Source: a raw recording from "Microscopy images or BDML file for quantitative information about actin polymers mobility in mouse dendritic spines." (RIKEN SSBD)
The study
The authors image cultured mouse hippocampal neurons before and after glutamate uncaging, a protocol for inducing structural long-term potentiation of spines, and ask how actin filaments affect the movement of large molecules inside spines. Other recordings use soluble EGFP or EGFP5 fills, or EGFP-tagged cofilin or Tiam1 mutants; some cells carry ADF/cofilin or control shRNA.

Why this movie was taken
It is one short example series, for CaMKIIalpha. It shows dendrite and spines of a neuron (12-15 days in vitro). Left: CaMKIIalpha-EGFP. Middle: mCherry cell fill. Right: merge, EGFP green, mCherry magenta; channel identity is inferred. Each frame is probably a maximum projection, so depth is lost. Each panel is 17.7 µm wide (0.046 µm per pixel). There are 5 unevenly spaced frames; the archive lists only -20, +1, +10 and +30 min. Uncaging is at time 0; frames 1-2 are inferred to precede it and frame 3 to be about +1 min. The target spine is unmarked and pulse settings are unknown. Black edges are probably drift-correction padding. Contrast is fixed per channel, without bleach correction; the brightest areas may be saturated.

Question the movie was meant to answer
Do spine shape and the distribution of CaMKIIalpha-EGFP relative to the mCherry fill change after glutamate uncaging, and if so, where and when?

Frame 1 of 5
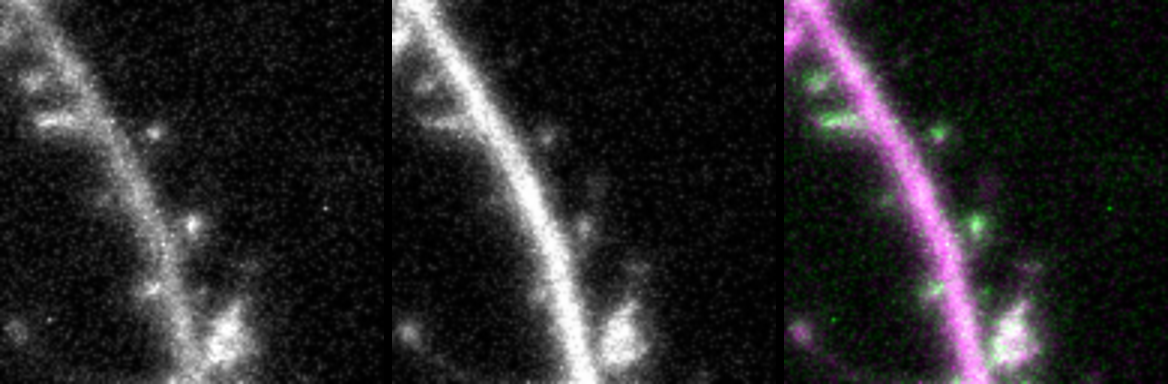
This stretch of a hippocampal dendrite is at rest before uncaging, with CaMKIIα already concentrated in several of its spines. Each spine is a small compartment that usually receives one excitatory synapse, and its neck restricts exchange with the shaft. The mCherry fill diffuses freely and so reports roughly how much cytoplasm lies at each point. CaMKIIα-EGFP instead reports where the kinase is held: it assembles into large, mostly dodecameric holoenzymes which, in other work, bind F-actin at rest (mainly through CaMKIIβ subunits) and the NMDA-receptor subunit GluN2B after Ca²⁺/calmodulin activation.

The fill is brightest in the thick shaft and faint in the small spines, as their volumes predict. The kinase does not follow volume: it is modest in the shaft but stands out in two small heads on one side and in the elongated spine on the other, probably through binding to actin or the postsynaptic density. The large, irregular protrusion beside the shaft is rich in both markers; it may be one big spine or several overlapping in projection, and possible saturation makes its enrichment hard to judge.

Uncaged glutamate should admit Ca²⁺ through NMDA receptors at one spine, testing whether that head enlarges and whether its kinase gain exceeds its volume gain.

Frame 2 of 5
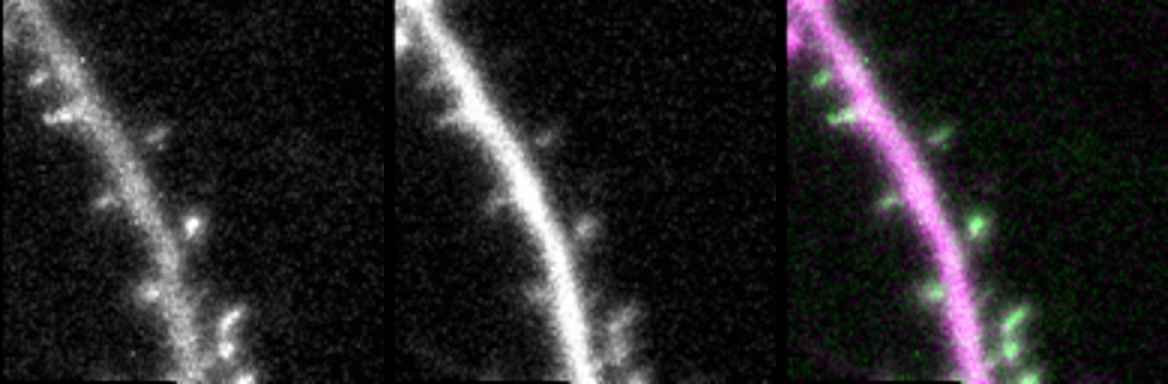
The dendrite keeps remodelling, or shifting in depth, before any inferred stimulus, while its small spines hold on to CaMKIIα. The largest change is beside the lower shaft, where the bulky mass has lost almost two thirds of its mCherry but only about 40% of its EGFP. In its place are an elongated head and smaller spots that are strongly enriched in kinase but only faintly filled. This favours overlap over one big spine: the mass probably included these spines under a larger, cytoplasm-rich structure that has since moved, retracted or left the imaged depth. An isolated fill-rich spot across the shaft has also gone, which fits either a passing process or a changed depth range.

The bright small head on the same side as the mass persists with an almost unchanged kinase-to-fill ratio, so local retention looks stable there. The next head up is fainter and more elongated, and a thin spine opposite has become clearer in both markers. Farther up that opposite side, the long kinase-rich spine shortens from about 2.1 to 1.7 µm, and the head above it loses a little of both markers. Ordinary actin-driven motility or tilting could do all this. These baseline shifts mean that later enlargement must exceed them, be local and be sustained to count as a response.

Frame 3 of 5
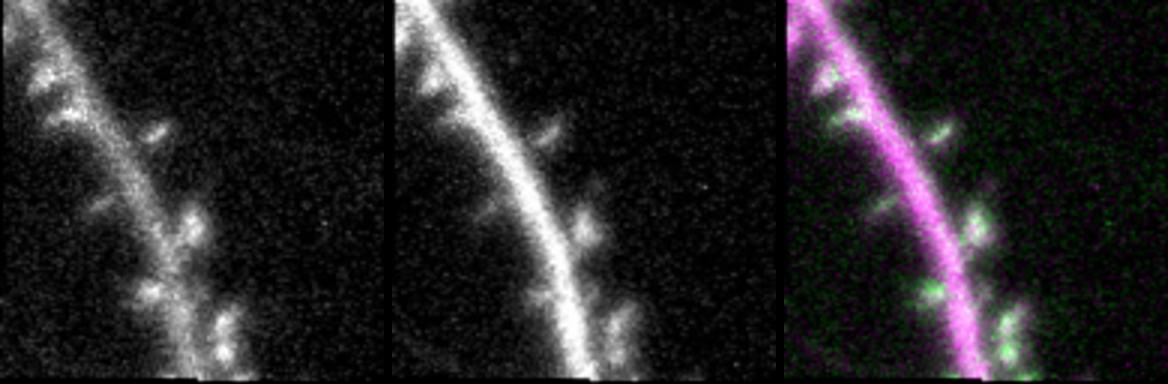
Several spines gain cytoplasm at the inferred first minute after uncaging, and in these the volume gain outpaces the CaMKIIα gain. The largest relative rise is in the uppermost head, on the side away from the mid-shaft head: its mCherry is about three times either baseline value, while its kinase rises only about 1.4-fold, so its enrichment roughly halves. The small bright head midway along the shaft does likewise. Its fill more than doubles, while its kinase rises about 1.6-fold, spreading across the larger head without a matching rise in peak. In spines elsewhere, stimulated heads swell rapidly before settling to a smaller, stable enlargement (PMC6763442). Such swelling follows Ca²⁺ entry and actin polymerisation; CaMKIIα mutated to mimic autophosphorylation loses its F-actin binding (PMC4968397), so activation may also loosen the kinase from actin. This would allow volume to lead kinase capture, though neither Ca²⁺ nor actin is visible here.

The response is not confined to these two. The thin, elongated head between them, on the mid-shaft head's side, brightens in both markers, whereas the long spine just below the uppermost head gains nothing and a thin spine farther down that side fades. Several spines may have been stimulated, or motility and depth shifts may contribute. The lower spine opposite the mid-shaft head gains kinase with little added fill, so dilution is not general. Only persistence will separate potentiation from transient swelling.

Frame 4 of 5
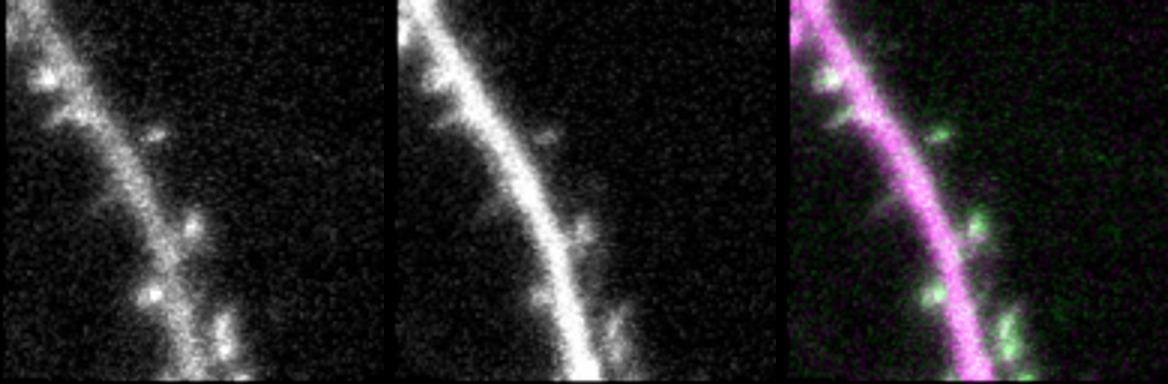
The spines now diverge: by this frame, inferred to be about +10 min, most of the swelling has receded, but the uppermost head stays enlarged. That head keeps more than twice its baseline mCherry after losing about a quarter of its early gain in signal, and its CaMKIIα holds at the raised level, brighter at its centre and drawn into a compact core. Kinase thus stays while some cytoplasm leaves, which makes this spine the best candidate so far for sustained structural potentiation. It also sits nearer the shaft than before uncaging, perhaps because its neck shortened or tilted.

The mid-shaft head has lost over 40% of its early mCherry and is narrower, but its kinase falls less, so it is again becoming enriched relative to volume. That fits a mostly transient expansion in which cytoplasm drains through the neck while kinase is retained, probably on actin or at the postsynaptic density. The thin, elongated head farther up on the same side shortens and loses half its fill but keeps a small kinase-rich head, and the lower cluster also loses fill. The long spine just below the uppermost head dims further in both markers. The shaft stays similarly bright, so bleaching alone cannot explain these local losses; tilt or depth could contribute. Across the shaft, the lower head is more compact and brighter at its centre, but its total kinase has not risen.

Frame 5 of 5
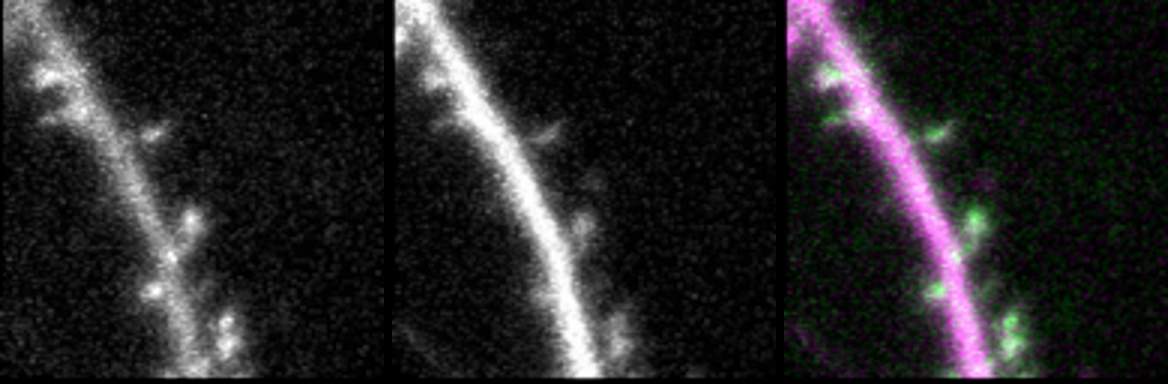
By this last frame, inferred to be about +30 min, one spine has kept its enlargement: the uppermost head still holds about twice its baseline mCherry, and its CaMKIIα remains roughly a third above baseline. Volume and kinase have therefore both settled above their starting levels after an early peak in fill, the pattern expected of structural potentiation (in other work, a rapid peak followed by a stable plateau, PMC6763442). Its kinase-to-fill ratio is still below baseline, so kinase has accumulated less than volume.

The mid-shaft head instead returns close to its starting fill and ratio, with kinase only slightly above baseline, which supports mostly transient expansion with kinase retained. A kinase-containing neck runs from it to the shaft, where a compact CaMKIIα spot, the brightest along the shaft axis, has appeared at the base. That spot could be a local cluster or a spine seen end-on; the near-saturated mCherry shaft cannot show whether it also has extra volume.

The lower head across the shaft loses fill and kinase, so its rise did not last. The thin, elongated head farther up on the mid-shaft side extends again in both markers, while CaMKIIα in the lower cluster again resolves into two heads, through motility or tilting. With the target unmarked and one series, the uppermost spine is a candidate for potentiation rather than proof of it.

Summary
Dendritic spines hold CaMKIIα more firmly than cytoplasm. The mCherry fill follows volume, whereas the kinase can be held, in other work, on F-actin or at the postsynaptic density through GluN2B. Before the inferred stimulus (frames 1-2, the first probably -20 min), several small heads were already kinase-rich relative to fill. The dendrite was also changing: the bulky mass beside the lower shaft lost much of both markers, leaving smaller kinase-rich spines visible, and a long spine near the upper shaft shortened.

At about +1 min (frame 3), the uppermost head tripled its fill and the mid-shaft head more than doubled its own, each gaining less kinase, so their enrichment fell. A thin head between them, on the mid-shaft side, also gained fill. The spines then diverged. The mid-shaft head lost most of its extra fill by about +10 min (frame 4) and was near baseline by about +30 min (frame 5), again kinase-rich. The uppermost head kept about twice its baseline fill and about 1.4 times its baseline kinase. Ca²⁺ entry with actin remodelling could drive the early swelling, but neither was imaged.

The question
The movie answers partly. Spine shape and the kinase-to-fill relation both change, in two patterns. The mid-shaft head is compact and kinase-rich in frame 2, swollen with diluted kinase in frame 3, and smaller and enriched again in frames 4-5: mostly transient expansion with kinase retention. The uppermost head enlarges in frame 3 and remains enlarged through frame 5, with a lasting but smaller rise in CaMKIIα. A rapid peak followed by a stable plateau is the course of spine potentiation in other work (PMC6763442), so it is the best candidate here.

Uncaging cannot be assigned as the cause. The target is unmarked, frame times are inferred, several spines changed together in frame 3, and frames 1-2 already differ. Projection, tilt and near-saturation limit volume estimates, and the uppermost head moved nearer the shaft. A neighbouring spine within the same stretch lost signal meanwhile, so a general brightening cannot explain its gain.

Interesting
1. A thin spine across from the mid-shaft head is barely visible in frame 1, distinct in frame 2, fades in frame 3 and is nearly gone in frames 4-5, losing kinase along with fill. It may be a short-lived protrusion, or it may have shrunk as neighbours swelled. Confidence is low, because it could have left the imaged depth. Full z-stacks with unstimulated controls would test this.

2. A compact CaMKIIα spot appears in frame 5 where the mid-shaft neck meets the shaft. It could be kinase caught at the spine base, a shaft cluster or another spine seen end-on. Confidence is moderate that the spot is real and low on its cause. Super-resolution imaging with PSD-95 and actin markers, plus FRAP, could separate these.

3. Swelling at about +1 min dilutes CaMKIIα in both the uppermost and mid-shaft heads, and the ratio then recovers fully only where volume falls back. Cytoplasm may enter at once while kinase capture lags, or binding sites may be limiting in the enlarged head. Confidence is moderate in the dilution and low in the reason. Marking the target and imaging each minute with PSD-95 and actin labels would test this.

4. The lower mass disperses between frames 1 and 2, yet kinase-rich heads remain. A passing cytoplasm-rich process may have overlapped stable spines. Confidence is moderate; fast three-dimensional imaging and sparse two-colour labelling of neighbouring neurons would test it.

